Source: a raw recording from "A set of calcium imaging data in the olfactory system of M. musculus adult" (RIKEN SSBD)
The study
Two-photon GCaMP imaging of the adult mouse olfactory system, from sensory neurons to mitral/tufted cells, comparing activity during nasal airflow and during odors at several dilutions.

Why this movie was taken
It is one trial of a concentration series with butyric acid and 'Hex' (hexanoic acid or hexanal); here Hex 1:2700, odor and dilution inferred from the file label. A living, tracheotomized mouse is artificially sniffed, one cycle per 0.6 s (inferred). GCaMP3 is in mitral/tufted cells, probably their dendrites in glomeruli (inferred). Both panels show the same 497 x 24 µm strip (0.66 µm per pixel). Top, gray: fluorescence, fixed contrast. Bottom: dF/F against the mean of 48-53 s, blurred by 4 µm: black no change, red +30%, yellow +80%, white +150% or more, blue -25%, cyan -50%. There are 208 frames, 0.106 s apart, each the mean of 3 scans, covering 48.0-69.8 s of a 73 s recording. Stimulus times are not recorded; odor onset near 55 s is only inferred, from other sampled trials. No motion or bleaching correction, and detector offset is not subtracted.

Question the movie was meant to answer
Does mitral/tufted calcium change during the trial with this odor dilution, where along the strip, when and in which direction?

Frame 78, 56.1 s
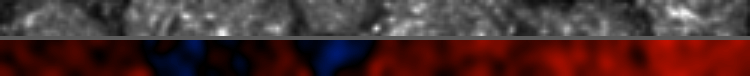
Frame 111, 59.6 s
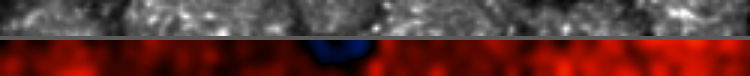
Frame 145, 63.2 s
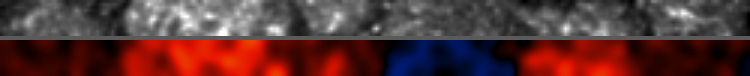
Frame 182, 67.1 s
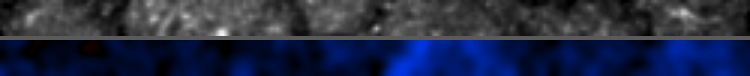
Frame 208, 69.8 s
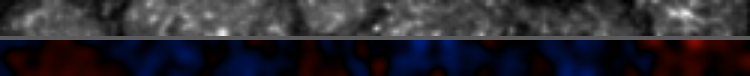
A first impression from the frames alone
A focal after-response in the third glomerulus outlasts that of the rest of its tuft. The third patch rises mainly around the end of odor, and the rise is uneven. A spot much smaller than the patch is strongest at about 63.2-63.5 s. It is still raised at 64.1 s and stands out again at 66.0, 67.9, 68.5 and 69.2 s, while the rest of the patch is near or below baseline in most of these frames. A streak at about the same place is brighter in the raw fluorescence at 62.8-63.5 s. One cell or dendritic branch may carry a long, recurring after-discharge that averaging over the patch hides. The brief third-patch rise near 68 s in the notes may come mostly from this spot.

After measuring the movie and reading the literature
One dendrite bursts apart from its glomerulus
In one of five trials, a streak a few micrometres wide inside a mouse olfactory-bulb glomerulus, probably a single dendrite, showed four calcium bursts in the seconds after a weakly effective odor that its surroundings shared little or not at all.

What could not be tested comes first. There is one trial per dilution, one animal, no blank-air trial and no morphology, and the source paper could not be read. Cause, cell identity and repeatability are therefore open.

A glomerulus holds the dendritic tufts of several tens of output cells. In the third patch a thin oblique streak is seen in 5 of 5 movies. In Hex 1:2700 its lower end rises to 0.60 at 62.5-64.3 s against 0.16 for the rest, returns to baseline at 64.8 s, and bursts again near 66, 68 and 69 s. Four of four post-odor windows exceed anything seen before odor in any movie, at every assumed gain from 1.0 to 2.5. At 66 and 69 s the surround is flat, it does not dim, and the neighbouring patch does not move. Neither a focus change nor a brighter copy of the patch explains this well.

The repeat is weaker. The full pattern appears in none of the four other movies. An excess near 63-64 s appears in both other Hex trials at gains up to 1.5, in one at 1.7-2.0, and in neither at 2.5; a later burst appears in Hex 1:8100 only. Butyric acid trials show none afterwards, 0 of 2 at every gain, although the spot responds strongly with its glomerulus during the odor (correlation 0.98).

Several results go against 'after-discharge'. A smaller excess comes during the odor (57-61 s) at every gain, pre-odor excesses reach 0.17, and activity after 65 s does not align between trials. The spot is on average not suppressed during odor in the very trial with the largest bursts, so rebound does not account for them. Other local hot-spots exist: an edge window in patch 5 is almost as strong in this movie, and 4 of 126 windows outside patch 3 pass a loose late criterion. The spot is exceptional in this trial, less so in the others (92nd-98th percentile).

My reading is a separate dendrite with partly independent bursting, perhaps made more likely after Hex. That averaging hides it is half right: removing the spot abolishes the patch response at 66 and 69 s, but takes away only about 29% near 68 s.

The nearest paper I opened is PMC5890244: sister cells agree for the strongest ligand and diverge for others. PMC4254087 shows asynchronous bursting in adjacent mitral cells. What is left as new is small: recurring post-odor bursts seen within a glomerulus in one streak, in one trial. Repeated Hex and blank-air trials with sparse labelling would decide.

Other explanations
1. Focus or lateral shift (about 4%): against, compact rise without matching dimming, stable patch 2, no gain dependence. A local axial movement cannot be excluded in one plane, and patch 3's own estimate (0.2-0.4 px) is only explained, not disproved.
2. Higher-gain copy of the patch, or less dilution by out-of-focus light (about 10% for this movie): against, 4 of 4 windows pass up to gain 2.5 and the rest is flat at 66 and 69 s. For the 63-64 s excess in the other two Hex trials this rival is NOT excluded, because it fails at higher gains. The gain is not constant either: a model fitted before odor underpredicts the spot during butyric acid by 0.41-0.49.
3. Another cell type, such as an external tufted or juxtaglomerular cell (about 25%): fits bursting and shared tuning; labelling is only inferred in the record.
4. Local event in one branch (about 15%): the upper streak rises at 63 and 68 s (+38, +25) but not at 66 and 69 s (+1, -2). It may be a different process, since it follows the patch at correlation 0.92-0.99.
5. Selection or noise (about 3%): z 5-11 and 99.9th percentile, but about 3% of windows elsewhere also pass a loose criterion, so some local independence is common in this strip.

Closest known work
Nearest opened: PMC5890244 (passages): sister M/T cells of the M72 glomerulus respond alike to its strongest ligand and diversely to most others. Same: here the strongly driving odor is shared and the weak one diverges. Differs: awake spikes, first sniff only. Left as new: post-odor bursts in one dendrite-like streak inside a glomerulus, in one trial.
PMC4254087 (passages): adjacent mitral cells of anesthetized rats burst asynchronously. Differs: bursts typically over 100 s, here about 0.5-1 s; sister status unknown.
PMC13066794 (passages): OFF responses of M/T dendrites, inverted relative to ON, at glomerular scale; sister dendrites pooled.
PMC8982644 (passages): intrinsic bursting in mitral cells, spiking eased by hyperpolarization, slices.
PMC6265328 (passages): response microdomains within glomeruli from mixed sensory input, rare in OMP+/-.
PMC6175855 (passages): few mitral cells respond when one glomerulus is driven.
PMC4937346 (passages): granule cells, not informative here. PMC3610170 (passages): offset responses from sniff bursts, glomerular scale.
Not available: PMC3208311 (Dhawale 2010, sister mitral cells).

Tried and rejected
Rejected: the spot outlasts the patch continuously (baseline at 64.8 s); the rise near 68 s is mostly the spot (29%); late activity is time-locked across Hex trials; the 63-64 s excess is a firm repeat in the other Hex trials (gain-dependent). Phase-correlation registration was too insensitive; a check crashed and was replaced by a check. Possible processing causes: frames are means of 3 scans, smoothed, gamma-encoded, with offset not subtracted. I inverted the gamma and used the gray panel. An unsubtracted offset scales dF/F but cannot create bursts at fixed times; smoothing could widen the spot but not make it brighter than its surround. The movie excerpt (48-69.8 s) limits the baseline and the later follow-up.

